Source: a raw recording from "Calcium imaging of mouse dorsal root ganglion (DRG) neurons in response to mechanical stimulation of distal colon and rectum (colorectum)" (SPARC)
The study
The authors remove mouse colorectum, spinal nerves and dorsal root ganglia (DRGs, T12 to S1) still connected, keep them in Krebs solution at 32–34°C, and image DRG neurons while stimulating the colorectum by distension, mucosal shear and then chemicals. The aim is to characterize the afferents' responses and map where in the DRGs they lie.

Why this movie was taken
It is one of many recordings, one ganglion and stimulus each. Here: T13 DRG, male, 18.1 weeks, zymosan group; the file name indicates mucosal shear (fluid flow along the lining; 20–30 ml/min in the study). VGLUT2 neurons express GCaMP6f (brighter when calcium rises). Only a small share of a ganglion's neurons serve the colon. Widefield. Top: fluorescence, reduced in size. Bottom: same field, aligned, each spot's rise over baseline relative to its surroundings (black none, white 4%), lightly smoothed in space and time; it hides field-wide changes, and focus shifts, movement or debris can light it up; rings or crescents are probably dust. 175 frames, one in 12 of 2100 kept, over about 35 s (timing inferred from this mouse's other recordings); brief events can be missed. Stimulus onset and scale not recorded. Not chosen for its content; may be uneventful.

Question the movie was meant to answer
Do any neurons in this ganglion change calcium during mucosal shear, and if so where and when?

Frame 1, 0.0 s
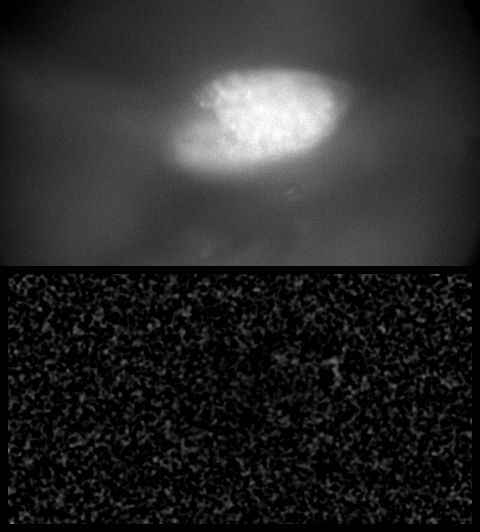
The T13 ganglion holds the cell bodies of sensory neurons, each pseudounipolar: one axon branch runs out to a target such as skin, muscle or viscera, the other into the spinal cord. Its few colonic afferents would reach the gut through the splanchnic pathway. When flow drags on the mucosa, mechanically gated channels in sensitive endings can depolarize them. Spikes then travel to the ganglion, and in DRG neurons generally they open voltage-gated calcium channels in the soma, so GCaMP6f brightens over a fraction of a second and fades more slowly. Zymosan in the colon is used elsewhere to produce lasting afferent hypersensitivity, so this animal's endings may be sensitized, though one ganglion cannot show that.

At this moment the ganglion appears to be at rest. VGLUT2 neurons fill it with GCaMP6f signal, packed so densely that widefield light from many depths blurs most cell outlines; the dimmer lobe at one end is probably deeper tissue or a nerve root. This brightness reflects expression and resting calcium, not firing. The change map shows mostly noise, with no round, soma-sized rise. A faint bent band at the ganglion's opposite end borders a dark patch, which suggests slight movement or focus shift at that edge rather than an active neuron.

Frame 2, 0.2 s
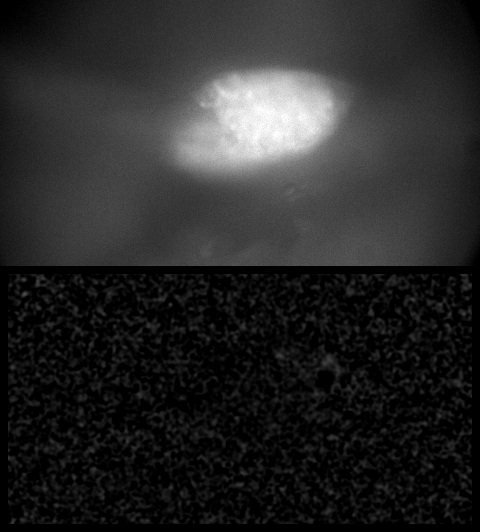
The ganglion stays at rest over this fifth of a second: no VGLUT2 neuron shows a round, soma-sized calcium rise, and the resting GCaMP6f pattern is essentially unchanged. The map's overall flicker weakens, but it does so outside the ganglion as well, so it does not report neurons quieting down.

The dark patch near one end of the ganglion persists while the band beside it fades and spreads into a faint partial rim. My earlier reading of movement or focus shift still fits, but there is another possibility. Because each spot is compared with its surroundings, a cell or small cluster sitting below its own baseline would also look dark with a pale halo. That could mean calcium there is lower now than at other times in the recording, but this is a guess. A later rise confined to this spot would support it, whereas edges shifting together would favour movement. Nothing yet indicates that shear has driven any afferent.

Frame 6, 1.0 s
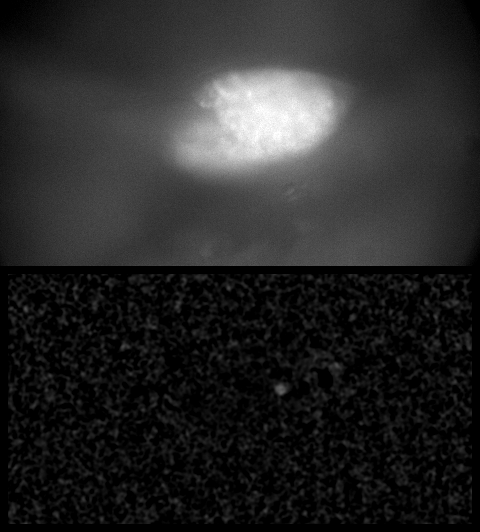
One VGLUT2 neuron in the middle of the ganglion's main body has probably just fired. A compact, round, soma-sized GCaMP6f rise emerges there by about 0.6 s, strengthens by 0.8 s and is still up at 1.0 s. A fast rise that then holds fits a short burst of spikes letting calcium into the soma, with slow clearance and indicator unbinding keeping it bright. The rise is only about 1–2%, probably because out-of-focus light from packed neighbours dilutes it.

A broad dimming near the dimmer lobe at 0.4 s, gone by 0.6 s, suggests a brief shift of the tissue. The neuron's signal outlasts it and has no paired dark edge, so movement is a weaker explanation.

Whether shear drove this cell is open: stimulus onset is unknown, and isolated DRG neurons can fire spontaneously. The separate dark patch stays dark, so its cause remains unsettled.

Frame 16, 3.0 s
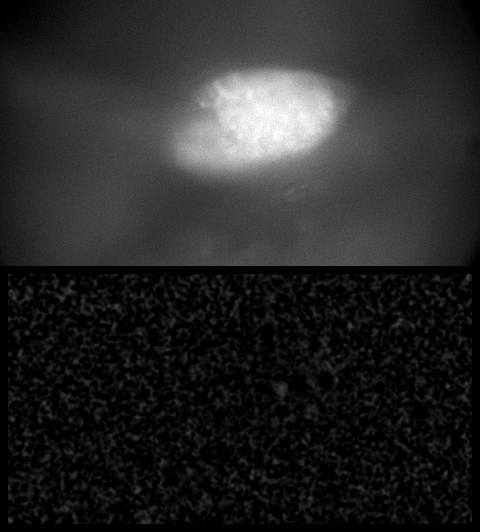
The active neuron is now partly recovering: its GCaMP6f signal wavers between about 1.1 and 1.4% until 1.8 s, then slides to about 0.8% by 3.0 s, roughly half its peak but still above the noise. A rise within a few tenths of a second, about a second near the top and then a second of decline supports a calcium transient over a lasting shift of the tissue. Irregular spikes probably held the calcium up until about 1.8 s, after which pumps and mitochondria began to clear it from the large soma. The temporal smoothing and sparse sampling cannot show the individual spikes.

No other VGLUT2 neuron joins in, so activity remains confined to one cell, without the coordinated onset that would hint at a shared stimulus. That leaves shear or spontaneous firing equally open.

The dark patch stays compact and in place while its pale rim keeps changing shape. In the plain fluorescence a small body inside the patch has begun to brighten steadily, by a few percent since 1.0 s. Slow refocusing or a slow change in the object itself could produce this.

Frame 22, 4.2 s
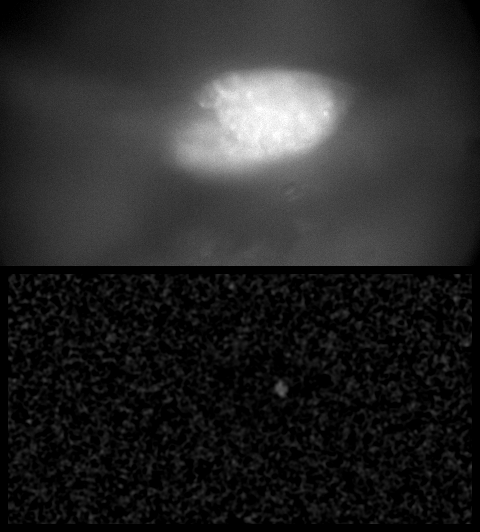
The active neuron has probably fired again before its calcium had fully cleared. Its GCaMP6f signal is still near 0.8% at 3.2 s, climbs to about 1.4% by 3.6 s and holds near 1.2–1.3% to 4.2 s as a compact, soma-sized rise. Further spikes adding calcium to an incompletely recovered soma would give this pattern, and repeated or sustained firing now fits better than the single short burst I first proposed.

The ganglion's texture is equally sharp at 3.0 and 4.2 s, so the sag between the two rises was probably not a focus effect. Calcium really fell by nearly half and then returned.

No other VGLUT2 neuron joins in, and one cell re-firing does not by itself separate shear from ongoing spontaneous discharge. At the dark patch, the small body keeps brightening smoothly in the plain fluorescence while the pale rim fades. A ramp lasting several seconds is unlike the quick rise of the firing neuron. A superficial object drifting slowly into focus is one explanation, and a slow change in the body itself is not excluded.

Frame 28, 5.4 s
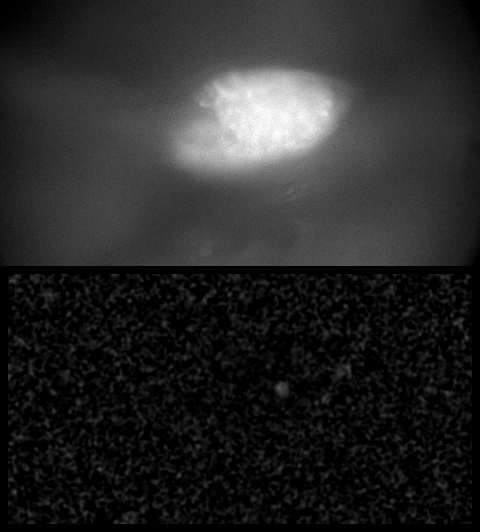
The active neuron first takes in more calcium, then begins to lose it. Its soma-sized GCaMP6f rise climbs from about 1.3% at 4.2 s to 1.7% at 4.6–4.8 s, the highest it has reached, and falls to about 1.1% by 5.4 s. The climb probably means spikes briefly came faster than the soma could clear their calcium. The fall suggests that firing then slowed and extrusion and mitochondrial uptake gained. Individual spikes cannot be resolved here.

The fall is unlikely to be a focus effect, because the ganglion's texture stays equally sharp. The tissue does make a small step between 4.8 and 5.4 s, less than a tenth of a soma's width. That is too little to cost a soma a third of its signal but may explain the faint irregular patches that appear at the edge beyond the dark patch, which fit such a step better than new neurons firing.

No second VGLUT2 neuron has convincingly joined in. A fluctuating discharge in one cell would fit an afferent driven by uneven flow or ongoing spontaneous firing.

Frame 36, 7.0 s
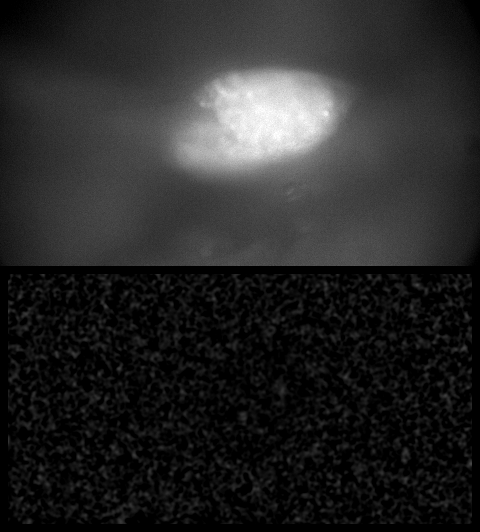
The active neuron has now largely recovered, probably because its firing slowed or stopped and calcium extrusion and uptake overtook entry. Its soma-sized GCaMP6f rise lingers near 1.1% to about 6.0 s, drops to about 0.7% by 6.4 s and is only a faint smear, a little above the noise, at 7.0 s. Defocus is a weak explanation, because the ganglion's texture has kept the same sharpness throughout.

The cell's calcium was therefore raised for nearly six seconds, with one partial recovery at 3.0 s and a peak near 4.8 s. That fits a prolonged, uneven discharge that adapted, a stimulus that ended, or a spontaneous bout that ran its course; without stimulus timing these cannot be separated.

The irregular patches at the ganglion's edge fade from about 6.0 s as the tissue settles back towards its earlier position, which supports reading them as a shift rather than neurons firing. The small body in the former dark patch keeps brightening smoothly. No other VGLUT2 neuron shows a convincing rise.

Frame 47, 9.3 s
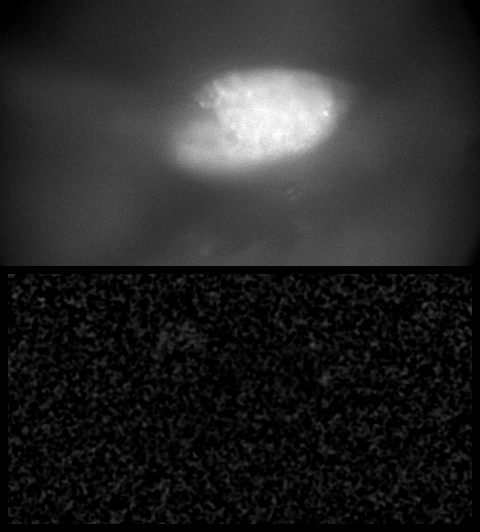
The first active neuron has returned almost to baseline. Its soma sinks to the edge of the noise by 7.4 s and stays there, so its discharge has probably stopped or become too sparse to raise calcium detectably, without another bout so far.

The small bright spot at the formerly dark patch, near the end away from the dimmer lobe, now levels off. The change map shows a compact rise from about 7.2 s to roughly 1.2% at 8.6–8.9 s, weaker by 9.3 s. In the plain fluorescence, however, the spot's core has brightened smoothly since the start, by about a fifth, and flattens near 8.4 s without clearly falling back. The map probably catches only the top of that ramp. An eight-second ramp to a steady level is unlike the rise and fall of the firing neuron, and the spot is only about half a soma's width. A small superficial or non-neuronal body settling into focus is therefore more likely than a second VGLUT2 neuron firing, although a slow change in its own fluorescence is not excluded.

A diffuse patch just outside the ganglion's opposite end appears over the same interval, which also suggests slight tissue movement. Nothing can yet be linked to shear.

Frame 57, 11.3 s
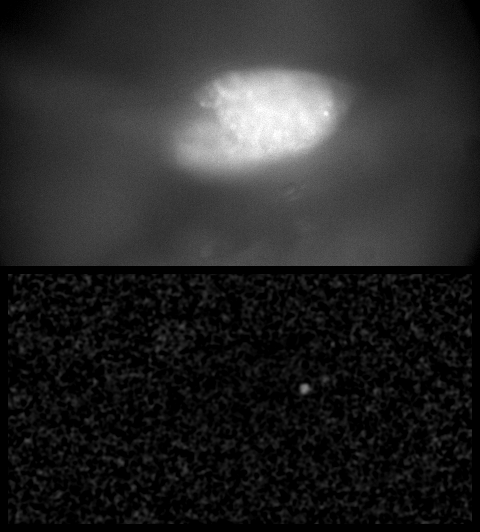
A VGLUT2 neuron has very probably just fired, in the main body a few cell widths in from the small bright spot. Its soma lifts faintly above the noise from about 10 s, is near 1% at 10.9 s and then reaches about 2% by 11.3 s as a compact, round GCaMP6f rise, the clearest so far. The steep part fits a burst of spikes opening somatic calcium channels, and the slow start probably reflects sparse early spikes. The tissue makes a small step near 10.9 s, but the rise is round, begins before that step and has no paired dark edge, so movement is unlikely. It lies about two cell widths from the first active neuron, toward this end, so it is a different cell.

The bright spot stays near 1% in the change map, touching about 1.3% at 10.7 s, and then weakens. A faint spot at the ganglion's nearby margin follows a similar course. In the plain fluorescence the bright spot hardly changes over this time, so shared slight movement or focus drift explains the pair better than weak firing in two cells.

Activity in two cells at different times fits asynchronous spontaneous firing, or shear reaching endings with different thresholds.

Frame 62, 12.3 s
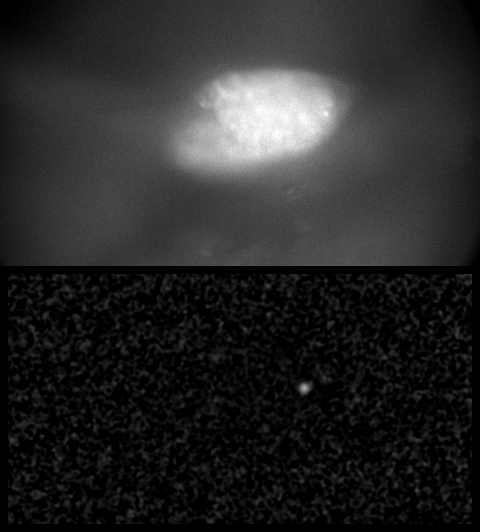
The newly active VGLUT2 neuron keeps taking in calcium for a few tenths of a second more, then begins a slow decline. Its compact, soma-sized GCaMP6f rise climbs past the 2% reached at 11.3 s to roughly 3% near 11.7 s, then slips to about 2.5% by 12.3 s. A rise this long suggests a train of spikes rather than one, although temporal smoothing stretches it. The slow fall probably means that firing has slowed and extrusion and mitochondrial uptake are gaining, or that sparse spikes still partly offset them.

The signal stays fixed in place while the ganglion's texture holds steady and the diffuse patch outside its opposite end fades, so real calcium entry is now the firm reading. The nearby bright spot sinks close to the noise instead of following this neuron, so the two do not share a time course. The first active neuron stays silent. One cell firing alone still cannot be tied to shear.

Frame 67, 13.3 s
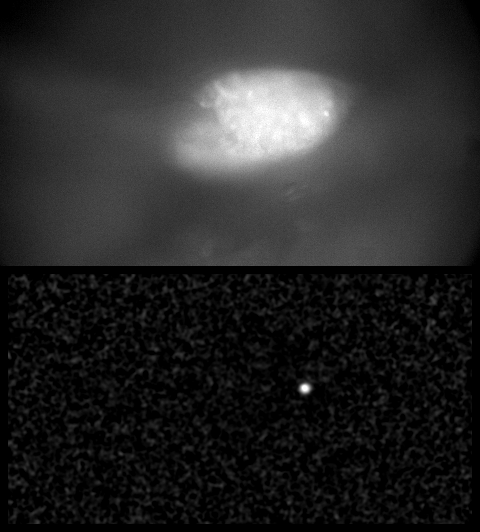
The second active VGLUT2 neuron has very probably fired again, more strongly, before clearing the calcium from its first burst. Its soma-sized GCaMP6f rise sags to a little over 2% by about 12.5–12.7 s, turns upward by 12.9 s and reaches the map's 4% ceiling at 13.3 s, so the true peak may be higher. A new spike train adding calcium to what remained would give this stepped climb. GCaMP6f also responds more than proportionally as calcium rises, so the larger step need not mean proportionally more spikes. The slow decline I described at 12.3 s was therefore only a lull between bouts.

The rise stays round and fixed with no paired dark edge, and the ganglion's outline holds, so refocusing is a poor explanation. The first active neuron and the small bright spot stay near the noise. Repeated bouts in one cell could reflect an afferent driven by continuing flow or intrinsic bursting; without stimulus timing, neither is favoured.

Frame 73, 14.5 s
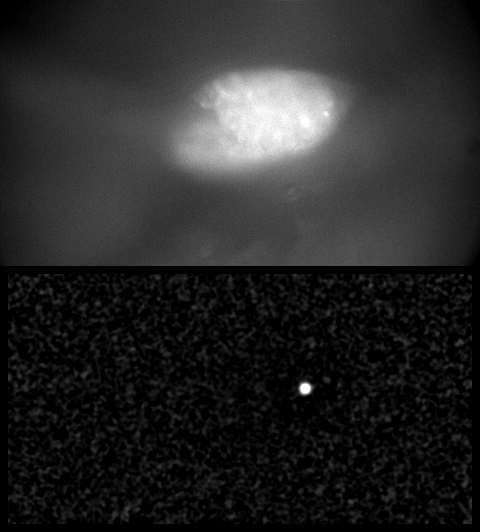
The second active VGLUT2 neuron keeps loading its soma with calcium, so the bout that began near 12.9 s is very probably a sustained spike train rather than one brief burst. Its GCaMP6f rise is at the map's 4% ceiling throughout, and the clipped core widens from 13.3 s to about 13.9 s and slightly further by 14.5 s, which reflects a higher peak, not a swollen cell. The plain fluorescence, which is not clipped by that ceiling, shows the soma as a round bright body whose signal relative to its surroundings has risen about 5.5% by 13.3 s, 7% by 13.7 s and 7.4% by 14.5 s. The steep climb therefore ended near 13.7 s. Calcium now creeps up only slowly, so entry is probably coming close to balance with extrusion and uptake, although indicator saturation could flatten the signal too.

The first active neuron stays silent and no neighbours join in, so the strong drive is private to this cell. The small bright spot keeps its steady brightness. One cell alone suits a single afferent's input or intrinsic firing, and shear remains unproven.

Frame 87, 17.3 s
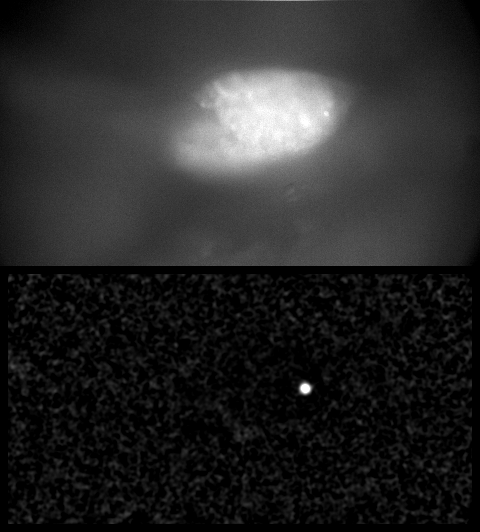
The second active VGLUT2 neuron holds its calcium high for nearly three more seconds, so entry and clearance are probably now close to balanced. Its GCaMP6f rise never drops below the map's 4% ceiling, and the clipped core keeps almost the same width, at most slightly narrower by 17.3 s, so the climb seen up to 13.9 s has given way to a plateau. Continued spiking is the likeliest support. Slow clearance from a heavily loaded soma, with mitochondria releasing calcium they took up earlier, could also prolong it, and indicator saturation could hide changes in firing rate.

A faint, diffuse patch appears at the ganglion's margin beside the dimmer lobe from about 15.9 s. It lacks a compact soma shape, so a small edge shift fits better than a deep neuron firing. The small bright spot sinks back toward the noise and the first active neuron stays silent. A sustained discharge in one cell suits a slowly adapting afferent under steady flow, but equally prolonged spontaneous firing.

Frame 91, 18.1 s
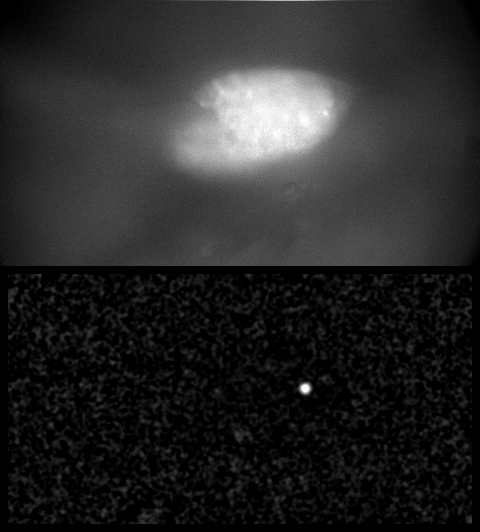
The second active VGLUT2 neuron is probably starting to lose calcium after its long plateau, as its firing slows and extrusion and mitochondrial uptake gain on entry. Its GCaMP6f rise still reaches the map's 4% ceiling, but the clipped core has become clearly narrower by 18.1 s, with a softer rim of intermediate signal around it. Because the soma stays fixed and the ganglion's texture remains sharp, a falling peak explains this better than defocus. The decline is slow, which would suit spiking that tapers off, or a heavily loaded soma clearing after spiking has stopped; clipping hides how far it has fallen. Adaptation to steady flow, weakening flow or the end of a spontaneous bout could each underlie it.

The faint patch at the margin beside the dimmer lobe persists and looks slightly more compact by 17.9 s, but it stays well under 1%, so weak firing there is only a possibility beside a small edge shift. The bright spot remains near the noise, and the first active neuron is still silent.

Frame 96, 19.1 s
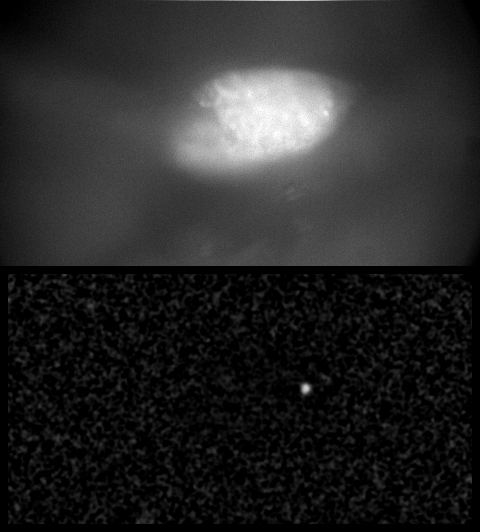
The second active VGLUT2 neuron is now losing calcium, as the narrowing core at 18.1 s suggested. Its GCaMP6f rise slips below the map's 4% ceiling at about 18.7 s and reaches roughly 3.2% by 18.9–19.1 s. The round soma also stands out less from its neighbours in the plain fluorescence, while the ganglion's texture stays at least as sharp, so defocus is a poor explanation. Firing has probably slowed or stopped, leaving extrusion and mitochondrial uptake ahead of entry. The fall flattens slightly over the last fifth of a second, which could be residual spikes or simply noise.

The faint patch at the margin beside the dimmer lobe fades into the noise by about 18.7 s, and another patch well outside the ganglion weakens too. That favours a small tissue or focus shift over a weakly firing neuron. The small bright spot shows only a faint smear, and the first active neuron stays silent. Whether shear ended, the ending adapted or a spontaneous bout ran out remains open.

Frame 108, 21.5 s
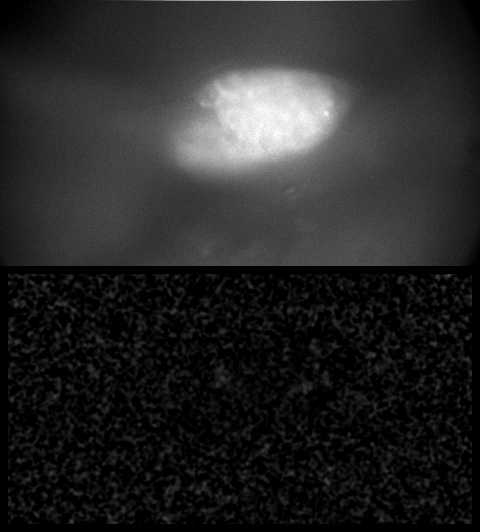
The second active VGLUT2 neuron has cleared most of its calcium, probably because its firing has stopped or become very sparse. Its GCaMP6f rise falls steadily from about 3% at 19.1 s to roughly half that by 20.3 s, is a faint but still compact soma near 1% at 21.1 s, and is close to the noise by 21.5 s. A smooth fall over about two seconds, with no renewed upturn, fits extrusion, mitochondrial uptake and indicator unbinding with little fresh entry, so the flattening at 19.1 s did not mark a new bout.

The ganglion's texture does not measurably soften by 21.5 s, so the fall is a real loss of calcium rather than defocus. A faint, irregular patch near 0.7% appears by 21.3–21.5 s close to the ganglion's opposite margin. It lacks a compact soma shape, so weak blurred activity in a deep neuron and a slight edge shift are both possible.

This cell's calcium was raised for about ten seconds. No other neuron clearly takes over, and its silence could mean adaptation, weakening flow or the end of a spontaneous bout.

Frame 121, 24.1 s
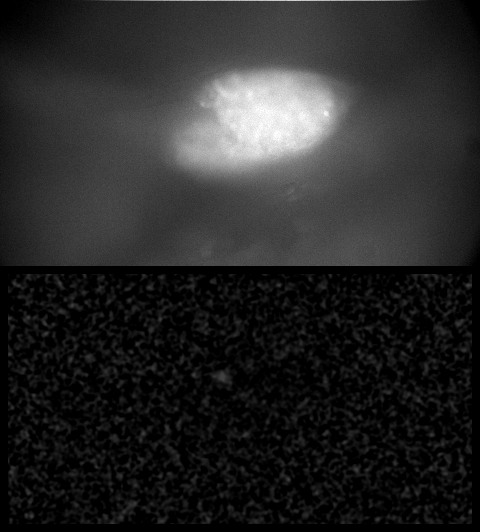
The ganglion is mostly quiet again. The second active VGLUT2 neuron loses its last trace of calcium slowly, staying just above the noise until about 22.7 s and then merging with it. Such a tail fits a heavily loaded soma finishing its clearance, perhaps with a few late spikes. The first active neuron stays silent.

The faint patch that appeared at 21.5 s persists at the main body's margin near the dimmer lobe, at a different place from the patch seen near that lobe between 15.9 and 18.1 s. It sags to about 0.6% at 22.3 s, reaches about 1.2% at 23.1 s and is near 1% and fairly compact at 24.1 s. The ganglion's texture does not change sharpness, so simple refocusing of the whole tissue is a weak explanation. Sparse spiking in a neuron there, perhaps a deep one blurred by overlying tissue, could produce it. A small shift of the textured edge remains plausible, especially as a patch well outside the ganglion flares to about 1.5% at 23.3 s. A steeper, rounder rise would favour firing. For now, nothing suggests a shared response to shear.

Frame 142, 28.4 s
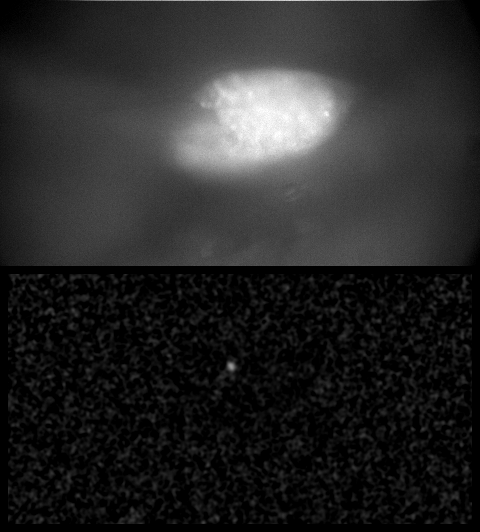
A third VGLUT2 neuron has probably started firing, just inside the main body near the margin beside the dimmer lobe. Its soma lifts faintly from about 26.6 s, stays near 1% through 28.0 s, then steps up to a compact, round GCaMP6f rise of roughly 2% by 28.4 s. A slow start followed by a step within half a second fits a few sparse spikes and then a denser burst opening somatic calcium channels. The rise appears in the plain fluorescence too, while the tissue holds still and no dark edge pairs with it, so movement is less likely.

This is the steeper, rounder rise I was looking for, but it lies a cell width or more from the faint patch. That patch weakens slightly by 25.9–26.4 s, returns near 1% at 27.2–27.8 s alongside the soma's first faint rise, and weakens as the soma brightens. It could still be edge shift, or light from a deeper neighbour.

The first two active neurons stay silent. Three cells firing in turn show no shared onset; different shear thresholds or spontaneous discharge remain possible.

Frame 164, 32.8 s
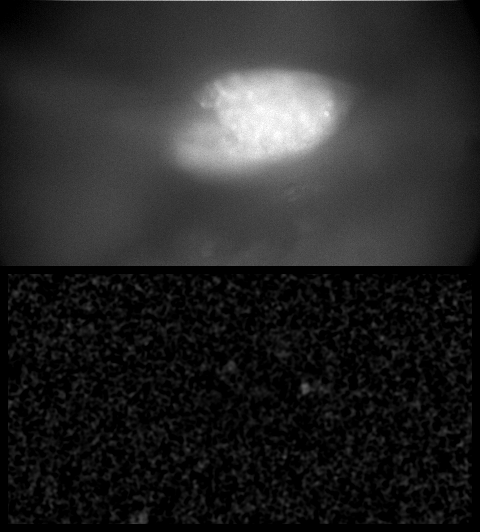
The third VGLUT2 neuron fires a bout and then clears most of its calcium. Its soma brightens past the 28.4 s level to a peak near 3% at about 29.8 s, slips to roughly 2% by 31.4–32.0 s and is only a faint smear near 0.9% at 32.8 s. A compact signal fixed in place for over four seconds, visible in the plain fluorescence too, firms up the reading as real calcium entry rather than edge shift. Spiking probably slowed after 29.8 s, letting extrusion and mitochondrial uptake win.

As it fades, the second active neuron starts another bout after some ten seconds of silence. A compact rise at its position emerges by 32.2–32.4 s, reaches about 1.5% at 32.6 s and is still clear at 32.8 s. The ganglion keeps its position and sharpness over these frames, so refocusing is unlikely. From about 29 s a diffuse patch near 1% has also glowed between this neuron and the small bright spot. It is broader and vaguer than a soma, so it could be a deep, blurred neuron or a local tissue change, and it weakens slightly as the second neuron brightens. Recurrent, staggered bouts would suit intrinsic firing or fluctuating input; shear remains unproven.

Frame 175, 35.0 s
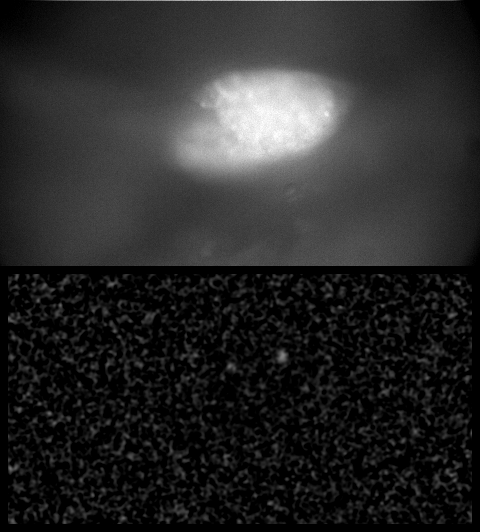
Three VGLUT2 neurons are now probably above baseline together, the clearest overlap so far. The second active neuron fluctuates between about 1 and 1.7% from 32.8 to 34.6 s as a compact soma, which supports a weaker new bout, and it has fallen to about 1% by 35.0 s, suggesting its firing has slowed.

A fourth soma, mid-length in the main body toward its long margin, is a faint smear below 1% at 33.2 s, compact near 1.4% by 33.8 s, and near 2% at 35.0 s. Its gradual climb suggests continuing spikes adding calcium. It lies about three cell widths from the first active neuron, so it is a separate cell, and the first neuron stays silent.

The third neuron's soma, down to about 0.6% at 33.8 s, turns up again to 1–1.2% at 34.2–34.8 s and about 1.5% at 35.0 s, with a matching rise in the plain fluorescence. It is probably beginning another bout, although noise rises across the whole field in the final frame, probably from smoothing at the recording's end.

Probably four neurons therefore changed calcium, in bouts of about two to ten seconds. Their overlap here could be chance among independently firing cells or a weakly shared drive. Without stimulus timing, shear-driven and spontaneous firing remain inseparable in this recording.

